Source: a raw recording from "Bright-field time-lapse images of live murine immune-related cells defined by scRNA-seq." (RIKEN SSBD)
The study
The depositors filmed single live mouse cells in bright field, then isolated each with an automated cell picker and assigned its type by single-cell RNA sequencing. One set covers three cell lines (T cell, leukemia, hematopoietic progenitor), imaged as a mixture (inferred from the file name); another covers primary blood CD4+ T, CD8+ T and B cells.

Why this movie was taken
It is one recording of many in a collection pairing live-cell images with sequencing-defined types, and was not chosen for any event. This cell was typed as the hematopoietic progenitor line. No treatment, stimulus or control is recorded; medium, temperature and substrate are unknown. Nikon Ti2-E, 20x objective, one focal plane, 30 frames 1 min apart (0 to 29 min). Grey levels are optical contrast and depend on focus; there is no reporter. The single-panel field is a 32 x 32 µm crop, enlarged 4x to 0.08 µm per pixel, with fixed contrast and no frames dropped or averaged. The crop appears re-centred on the cell in each frame (inferred), so travel across the dish cannot be read.

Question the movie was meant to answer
What do the outline, size and internal texture of this cell look like over 29 min, and do they change?

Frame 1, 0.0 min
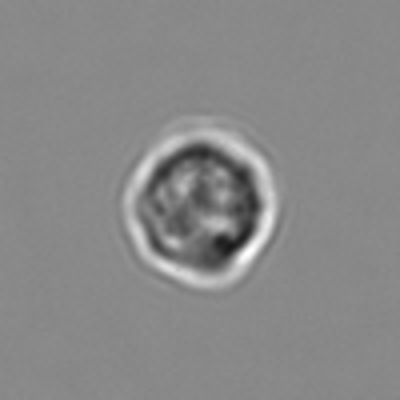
This cell is a mouse hematopoietic progenitor from a cultured line, a non-adherent blood precursor. Such cells typically have a large nucleus in a thin shell of cytoplasm holding mitochondria, vesicles and sometimes granules. Beneath the membrane, an actomyosin cortex sets the outline: its tension rounds the cell, while local weakening or actin polymerization lets blebs, ruffles or a leading protrusion push out. With no stimulus recorded, the movie probes how much this cortex and the contents rearrange spontaneously over half an hour.

The cell now looks intact and cortically tensed, roughly 12 by 12-13 µm including its refractile border, rounded but with flattened facets and blunt corners rather than a perfect sphere, so cortical tension is probably uneven. The continuous border argues against membrane rupture. One end bulges gently and seems to hold smoother material, perhaps organelle-poor cytoplasm, beside a dense patch against the membrane that could be a granule cluster, a vesicle or a fold. The rest of the interior is coarsely mottled, consistent with nuclear chromatin overlapped by organelles, though no nuclear boundary can be traced. A faint arc outside the opposite end is most likely a second, weaker exposure of the cell blended into this image, not a protrusion, and it makes the interior detail less certain too. No cleavage furrow or cluster of large blebs suggests division or apoptosis.

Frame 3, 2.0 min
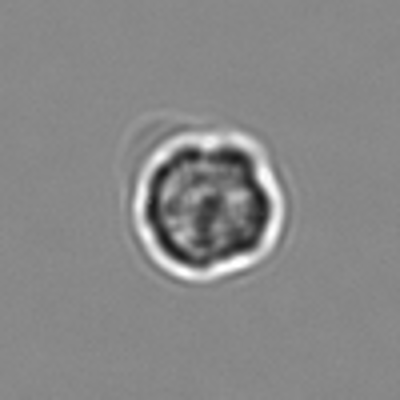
The progenitor is deforming its margin within minutes while its overall size holds. At 1 min one side bulges outward by about 1 µm over a width of about 5 µm, with dense material behind a paler border. This looks bleb-like: cytoplasm has probably pressed into a locally weak stretch of cortex, although a small actin-driven swelling is possible. By 2 min that bulge has been drawn back, and two shallow indentations crease the body, probably where cortical tension is locally high or between low lobes.

The clear cap outside another flank at 1 min, and its fainter, displaced trace at 2 min, are most likely not cytoplasm. They repeat the bright-and-dark edge of the cell at reduced contrast, as a second exposure of the moving cell blended into the image would, so they give no good evidence for a lamella or ruffle. The smooth bulge and dense patch seen at the start are gone, consistent with contents shifting or leaving focus, but the fading second image may also have altered them. The body measures about 13 by 12 µm at both times and keeps an unbroken border, arguing against lysis.

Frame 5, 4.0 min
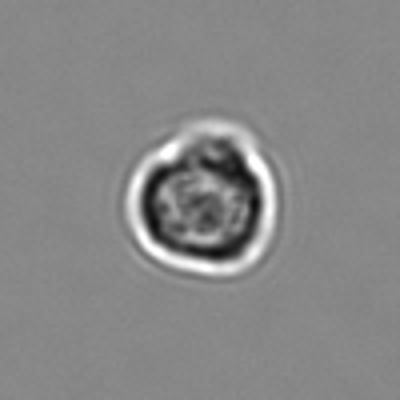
The progenitor goes from shallow creases to deforming its whole body. By 3 min the two indentations have largely smoothed and the cell is slightly elongated, about 13 by 11 µm, with blunt corners. By 4 min one end forms a broad lobe, roughly 7 µm wide and 2-3 µm high, between two shoulders, while the opposite side smooths out.

This lobe contains mottled material and a dense patch at its base, so organelle-bearing cytoplasm has probably flowed into it. Cortical contraction at the shoulders could squeeze contents toward a weaker end; actin-driven extension is also possible. Its softer border suggests a thinner or out-of-focus edge. The rounded mottled region staying behind may be the nucleus, too stiff to follow. The shallow, lopsided constriction gives little support for cytokinesis.

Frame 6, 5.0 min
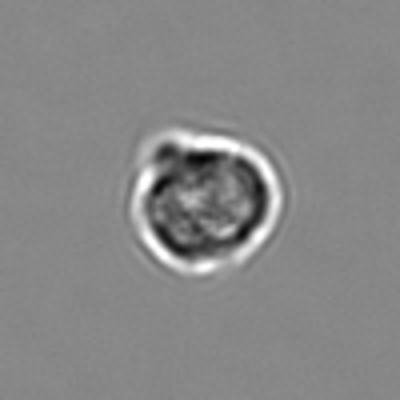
The progenitor has largely pulled its broad lobe back within a minute, so that protrusion was a transient deformation rather than a stable leading edge or the start of division. A sharp, gently curved border now spans most of the lobe's former site, and the body is rounder, about 12 by 11 µm. Recovery this fast fits an actomyosin cortex re-forming under the bulging membrane and contracting, with the displaced cytoplasm returning to the body.

Where one shoulder of the lobe had been, a smaller knob about 3 µm wide now projects, with dense material inside and a faint outer border. It may be the lobe's remnant shifted sideways or a new bulge at a neighbouring weak spot; rotation could also contribute. The border has also softened at roughly the opposite side, through local thinning or tilt out of focus. The mottled interior has rearranged too much to follow the suspected nucleus, so my idea that it stayed behind remains untested.

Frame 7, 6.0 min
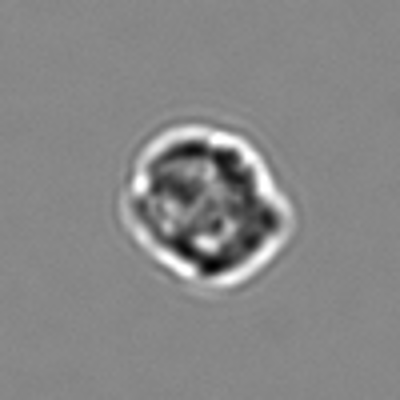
The progenitor has withdrawn its small knob and is now pushing out a different part of its margin, so protrusive activity keeps relocating instead of settling into one leading edge. A smooth, convex border has replaced the knob. Nearly across the cell, a blunt corner about 3-4 µm wide now projects beside a flattened flank, with dense material reaching into it and a thinner border at its tip. Cytoplasm is probably being pressed toward a locally weak stretch of cortex while the straight flank contracts, though actin polymerization could also drive the tip.

Rotation could instead have carried the knob there: the interior pattern has changed too much in this minute for any inclusion to be followed as a fixed mark. The outline is slightly larger, about 14 by 12 µm, more likely from flattening or a focus shift than growth within a minute. A refractile inclusion and neighbouring dense spots stand out more sharply, and may be vesicles or granules brought into focus as the cell's height or its contents shift.

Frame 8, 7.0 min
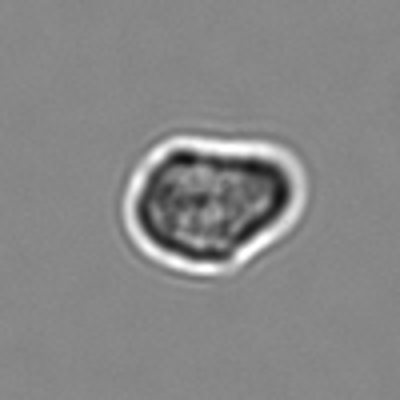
The progenitor has elongated, apparently by redistributing its cytoplasm rather than by growing: it now measures about 15 by 11 µm, longer on one axis and narrower across. The blunt corner has broadened into a smooth, rounded end about 7 µm wide, so for once a bulge has been enlarged rather than withdrawn within a minute. The long flank on one side has flattened and become slightly concave, while the other runs straight to a small kink. Cortical contraction along these flanks could be squeezing cytoplasm into the broad end. Actin-driven extension could also contribute, though no thin lamella is visible there.

The refractile inclusion and coarse dense patches have given way to finer, more even mottling, just as the whole border became uniformly thick. That points to a change in cell height or focus at least as much as to movement of the contents. The kink lacks a clear partner opposite, giving little support for a division furrow.

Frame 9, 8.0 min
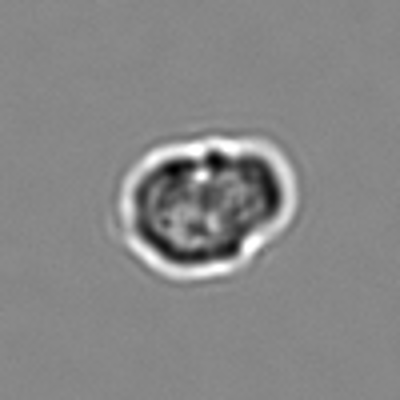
The progenitor is keeping its elongated form but tightening locally where the broad end meets the body. It measures about 14 by 11-12 µm, so overall size has barely changed. The kink has become a clear notch, now about 2 µm nearer the broad end, and the straight flank beyond it has rounded. Local cortical contraction or membrane folding probably deepened it, while cytoplasm filled out the neighbouring flank.

Across the cell, the slightly concave flank now bows outward and carries a dense nub about 1.5 µm wide between two small creases, with a refractile spot just beneath. The nub could be a small bleb, and the spot a vesicle, a granule or an optical effect of the fold. The notch now has a rough partner, weakening my 7 min argument against a furrow, but the opposite outline bulges rather than pinches in, so an amoeboid-like constriction fits better than cytokinesis. A faint arc outside the opposite end could be a new thin lamella, or only a fringe.

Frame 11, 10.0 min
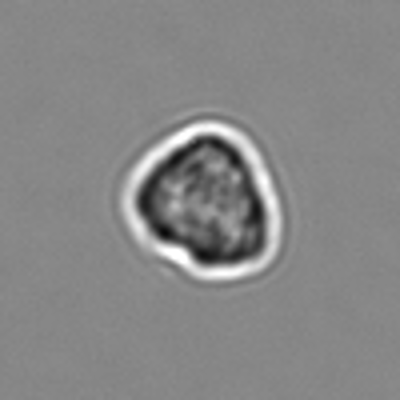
The progenitor has abandoned its elongated, polarized-looking form within a minute, showing that this axis was transient. At 9 min it is still drawn out, about 15 by 11 µm, with a sharper notch beside a tapering end. By 10 min it is a compact, rounded triangle about 13 µm across, so the end has probably been drawn back as cortical tension redistributed cytoplasm. Tumbling could also foreshorten the long axis, since one focal plane cannot show cell height.

The nub is gone by 9 min, fitting a short-lived bleb or fold. A single notch remains at 10 min, but on a different flank and with its steep side reversed. In-plane rotation alone therefore explains it poorly; a new crease or out-of-plane turn fits better. With no opposing indentation, the one-sided notch further weakens the furrow reading. The refractile spot spreads into an arc, then disappears as texture becomes finer, consistent with focus change or internal movement.

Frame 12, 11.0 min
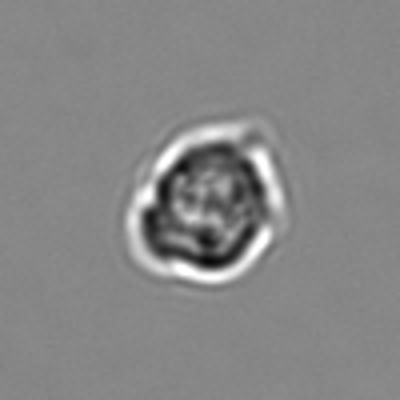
The progenitor has gone from a single notch to remodelling its edge at several sites at once, while its body stays about 12-13 µm across. A new step in one flank now sets off a blunt lobe about 5 µm wide, its other side bounded by a shallower crease near the 10 min notch. Local cortical contraction at the new step probably carved this lobe from the corner already there, rather than pushing out an entirely new one.

Nearly across the cell, the refractile border breaks at two corners about 7 µm apart, with faint, low-contrast material extending past the dense body. These are probably thin actin-driven ruffles or small blebs. The body keeps its strong contrast, so rupture is unlikely, though tilt could also dim these edges.

Inside, a rounded mottled region about 6 µm across stands out, possibly the nucleus, with a dense spot between it and the cortex, perhaps a granule cluster or fold. Refocusing may contribute to this sharper texture.

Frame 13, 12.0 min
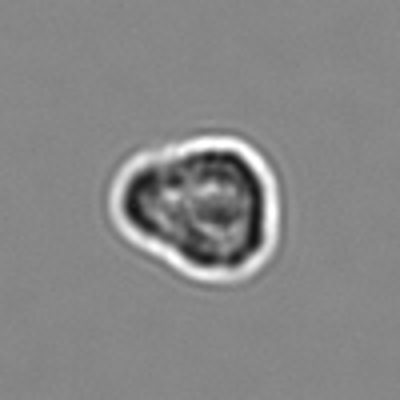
The progenitor is concentrating its deformation into one lobe while smoothing the rest of its edge. Both faint corner extensions are gone and a continuous refractile border runs in their place, so they were probably short-lived ruffles or blebs drawn back within a minute, though a change in tilt could also restore the edge.

The blunt lobe has widened from about 5 to 7 µm and stretched the cell to about 13-14 by 12 µm. The steep step beside it has opened into a shallow, blurred crease, and the opposite flank is gently concave. The cortex has probably relaxed at the step, letting cytoplasm fill the lobe, perhaps squeezed from the retracting side. A slight turn of the whole cell could have shifted the lobe too.

The cell is still about 8 µm across between these indentations, so nothing is pinching off. A rounded mottled region stays in the broader part, consistent with a nucleus outside the lobe, while a dense-and-bright pair at the lobe's base may be granules, vesicles or a membrane fold.

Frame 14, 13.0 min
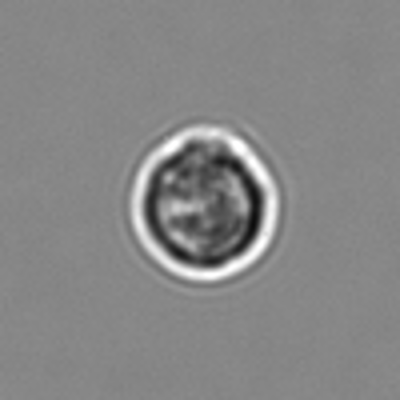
The progenitor has pulled in its broad lobe within a minute and become nearly round, now about 12 by 12-13 µm, so this protrusion too failed to become a stable front. Both indentations at its base are gone, and a smooth border with an even, dense rim now surrounds most of the body. The cortex has probably regained more uniform tension and returned the lobe's cytoplasm to the body. Tumbling that points the lobe along the viewing axis could give a similar outline. The loss of both indentations further weakens a division reading.

Rounding is incomplete: roughly a quarter-turn from the lobe's former site, a low cap about 4 µm wide rises about 1 µm, and the dense rim is interrupted beneath it. This may be a new bulge over locally weakened cortex, or the lobe's remnant carried round by rotation. Mottled material now fills most of the interior, so the suspected nucleus can no longer be singled out.

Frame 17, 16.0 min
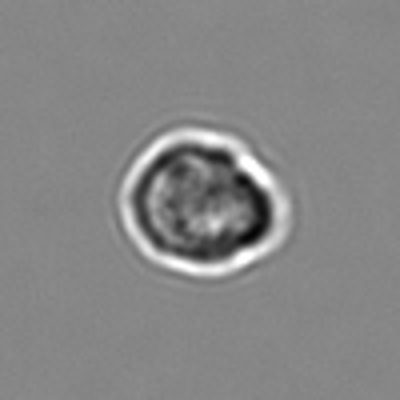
The progenitor breaks its near-round state and builds a new lobe over about three minutes, more gradually than most earlier bulges. At 14 min the low cap is gone and a dense crescent thickens one flank beside a slight shoulder. By 15 min the outline is angular, with a blunt corner next to a flattened flank. By 16 min a sharp notch cuts that flank, a shallower dent lies across the base, and the lobe stretches the cell to about 14 by 12 µm. Cortical contraction at the notch is probably pressing cytoplasm into a weaker stretch of cortex, whose paler outer border suggests a thin or tilted edge.

The 13 min cap, the 14 min shoulder and the 15 min corner lie successively farther round the margin, so the bulge may have travelled, or the cell may have turned. But another blunt corner at 15 min stands where the cap had been, so separate bulges are as likely, and the site stays put from 15 to 16 min. The interior pattern and a refractile spot roughly keep their places in that minute, so the last step of lobe growth is probably not the cell turning. The base is still about 7 µm wide, so this gives little support for division.

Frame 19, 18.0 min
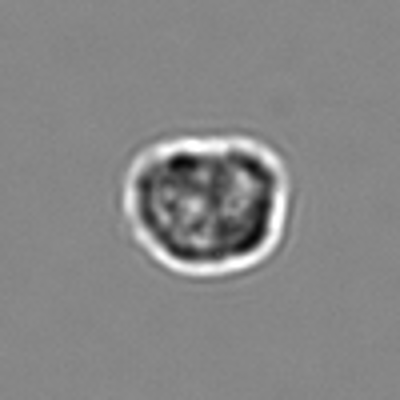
The progenitor extends its lobe further, then draws it in within the next minute, so slow build-up did not make this protrusion stable. At 17 min the lobe narrows to a blunt tip about 4-5 µm wide between the same notch and a deeper dent opposite, stretching the cell to about 15 by 11 µm. The interior pattern keeps its orientation from 16 to 17 min, so the lobe itself has lengthened rather than been turned into profile. Contraction at the base is probably squeezing cytoplasm forward, and the mottled, dense material inside argues against a thin actin lamella.

By 18 min a nearly straight flank replaces the tip and the cell is a compact, blunt-cornered body about 13 by 11 µm. The notch has given way to a shallower dip farther round the margin, beside a rounded shoulder and a dense patch. Notch and bulge may have travelled together, or the cell may have turned. A dark interior band now runs inward from the dip, possibly a surface fold or the edge of a nuclear lobe. No matching indentation lies across the cell, so cytokinesis remains unsupported.

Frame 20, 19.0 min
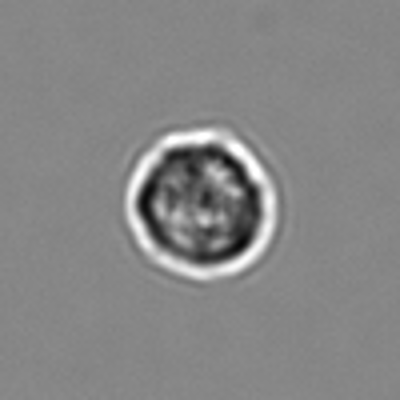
The progenitor rounds up again, reaching about 12 by 12 µm from 13 by 11 µm. Its projected area falls by about 6%, as expected if the same contents are gathered into a taller, more nearly spherical body as cortical tension evens out; true shrinkage cannot be excluded because cell height is unseen. The shallow dip has disappeared and the dense patch beside it has given way to a thinner, more continuous dark rim, suggesting that the patch was at least partly a fold or locally thickened edge.

Rounding is again incomplete. A low, blunt corner now stands near the former dip, with a paler border about 1 µm wide at one edge, and a flattened flank runs from it to a slight inner step. This may be a weak cortical site beginning to bulge, or a shoulder brought there by turning. The interior band has broken into separate dark spots as the dip vanished, which favours a surface fold over a nuclear lobe, though a focus change could also do this.

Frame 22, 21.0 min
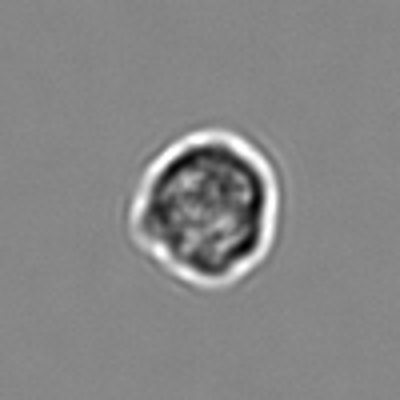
The progenitor turns the low corner into a lobe, then withdraws it within a minute and bulges elsewhere, so its cortex still does not hold one front. At 20 min the lobe is about 6-7 µm wide and stretches the cell to about 13 by 11-12 µm, with a sharp notch where the slight inner step was. The interior pattern keeps its orientation from 19 to 20 min, which supports the 19 min reading of a weak site starting to bulge, with contraction at the notch probably pressing cytoplasm into it.

By 21 min a smooth border replaces the notch and most of the lobe, consistent with cytoplasm drawn back under a more evenly tensed cortex. A little more than a quarter-turn from the old lobe, a blunt corner about 3 µm wide now projects with a paler border and a broken rim, and a second low bulge lies nearly opposite the lobe. A refractile streak under the nearby flank, if the same one, has barely moved from 20 to 21 min. New bulging therefore fits better than the old lobe being carried round by rotation, though tumbling remains possible.

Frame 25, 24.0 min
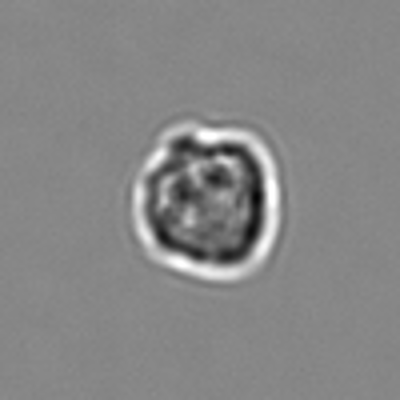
The progenitor keeps cycling between bulging and rounding, although some small protrusions now last at least a minute. At 22 min a smooth dome about 7 µm wide swells between a dent and a slight kink, lengthening the cell to about 13 µm, while the 21 min corner persists beside the dent. A thick dark rim lines the dome, so such a rim marks bulging as well as smooth margins and is no guide to cortical tension. By 23 min dome, dent and corner have gone and the body is rounder, probably as cortical tension evened out.

Near the former dent, a low, pale cap about 3-4 µm wide appears at 23 min. By 24 min a knob about 3 µm wide stands there, with creases at its base and dense material inside. Cytoplasm has probably entered a bleb over weakened cortex while contraction narrowed its neck; a ruffle folding back is possible. Tumbling could have brought the old corner here. Two dense spots sharpen inside, perhaps vesicles, granules or chromatin coming into focus.

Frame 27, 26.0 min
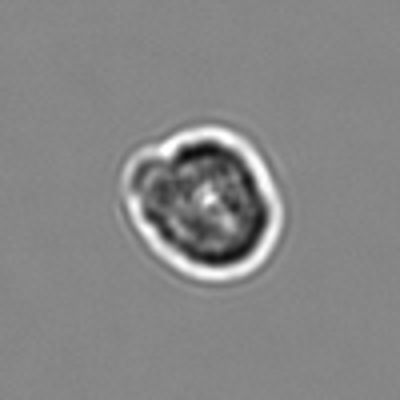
The progenitor has drawn in its small knob and, within two minutes, raised another bulge farther round the margin, so holding one protrusion for a minute did not establish a stable front. By 25 min a smooth flank with a thick dark rim replaces the knob, and the cell is roughly 12 µm across. A neighbouring flank bows out gently beyond a crease, and its dark rim is interrupted.

By 26 min a rounded lobe about 4 µm wide and 2 µm high stands near that interruption, stretching the cell to about 13-14 by 11 µm. Cytoplasm has probably pushed into a weak stretch of cortex there. The lobe's smooth dome and pale border suit a bleb, and the faint arc inside it could be cortex beneath the membrane or only a fringe. The crease has smoothed into a long, straight flank, leaving a notch on the lobe's other side. Turning could have carried the gap or knob round. The two dense spots give way to a central refractile one, through stirring or refocusing.

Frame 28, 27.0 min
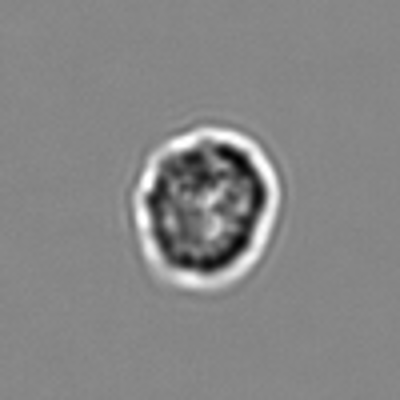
The progenitor has drawn in its rounded lobe within a minute, returning to a compact, slightly faceted body about 13 by 11-12 µm. The steep notch is gone and the refractile border now runs almost smoothly across the lobe's former site, so the cortex has probably re-formed under the bulge and pulled its cytoplasm back. Quick, complete retraction fits the bleb reading at 26 min, since blebs in other cells are drawn back over about 1-2 min [PMC4632591], though actin-driven extension remains possible.

Recovery looks uneven: the dark rim is still patchy beneath the old lobe, where dense mottled material lies close to the membrane, and a small gap in the rim farther round may be a remnant crease or a new weak site. The refractile spot, if the same one, has become an oblique streak but stays near the centre, where it would hardly move even if the cell turned, so turning or tumbling could still have hidden the lobe. At the far end the border has softened, through local thinning or tilt.

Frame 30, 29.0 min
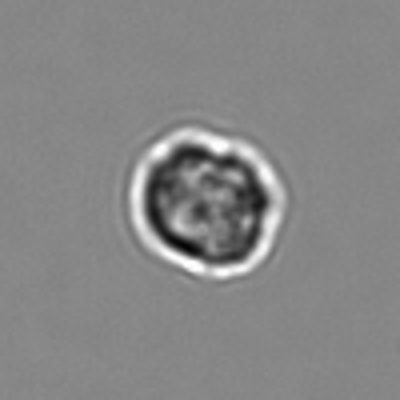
The progenitor ends as it began, with its cortex still giving way and recovering locally without forming a lasting front. By 28 min a pale nub about 2 µm wide projects beside a crease, over a broken rim, probably a small bleb or ruffle, while a dent forms nearly opposite. By 29 min the nub has flattened into a shoulder beside a sharper notch, and a low, pale corner sits over a dense spot on another flank. The body is about 12-13 by 11 µm.

Notch and dent both lie farther round in the same direction in the last minute, but by unequal amounts, about 45° and 20°, and the rest of the outline and the dense rim patches do not follow. A simple in-plane turn therefore fits poorly; separate remodelling or tumbling fits better. The opposing indentations are shallow and leave the waist wide, so they do not indicate a furrow.

Over 29 min, outline and texture changed repeatedly, but the cell shows no clear net growth, division or lysis. Cortical contractility is the most likely cause, though neither actin nor myosin was seen, and tumbling and focus probably account for some changes.

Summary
A cell's actomyosin cortex balances internal pressure. Where it contracts, the outline creases; where it weakens, cytoplasm can bulge outward until cortex re-forms and pulls it back. In other cells a bleb expands for about 10-30 s and retracts over 1-2 min [PMC4632591]. This progenitor behaved as if it repeatedly passed through that cycle, although neither actin nor myosin was seen and 1 min sampling would miss many expansions. It began nearly round, showed a small side bulge at 1 min, and then a broad lobe with dense contents at 4 min that was largely withdrawn by 5 min. It was elongated from 7 to 9 min, and compact again at 10 min. Another lobe widened at 12 min and was gone at 13 min; a slower one built from 14 to 17 min and retracted by 18 min. Smaller lobes, knobs and corners came and went from 20 to 29 min, most within a minute or two. Protrusions kept relocating, and none became a lasting front. The cell stayed bounded, without a furrow, progressive shrinkage or lysis. Tumbling and focus shifts probably contributed to some changes. The clear cap outside the cell at 1-2 min is most likely a second exposure blended into the image, not a protrusion.

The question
The movie answers partly. Outline changes are clear: rounded at 0 min, elongated at 7 min, lobed at 12 min, compact with a blunt corner at 21 min, and rounded with a notch at 29 min. Size shows no clear net change: including the refractile border, the cell spans about 12 by 12-13 µm at 0 min and 11 by 12-13 µm at 29 min, with temporary lengthening to about 15 µm at 7-9 and 17 min. Projected area stays between about 110 and 132 µm² without a clear trend, and is larger when the cell is drawn out than when it is round, as redistribution of a constant volume or tumbling of an elongated body would give. Volume is unknown because height is unseen. Texture alternates between finer (7, 10 and 22 min) and coarser (6, 20 and 25 min) without a trend; most interior patterns cannot be recognized a minute later, and one focal plane cannot separate organelle movement from refocusing or turning. Texture in the first minutes is less certain because two images overlap.

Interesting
1. Bulging sites sometimes lay successively farther round the margin, as from 13 to 15 min. This could be a travelling zone of cortical weakness, whole-cell turning or separate bulges. I have low confidence in any of these. Fast 3D imaging of a membrane and a nuclear marker would separate them.

2. The interior kept its orientation while a lobe lengthened (16 to 17 min) and while another emerged (19 to 20 min). These lobes were therefore probably true local deformations, not sides of a turning cell brought into view. I am moderately confident for these intervals only. Whether pressure or actin polymerization drove them is open: Lifeact with a membrane dye, plus Arp2/3 or myosin II inhibition, would test this.

3. Near-rounding recurred (2, 13-14, 19 and 23 min), with deformation between. This could reflect pulses of contractility, or just irregular fluctuations. Confidence is low with 1 min sampling of one cell. Imaging many cells every few seconds with a RhoA or myosin reporter, with and without ROCK inhibition, would test for a rhythm.

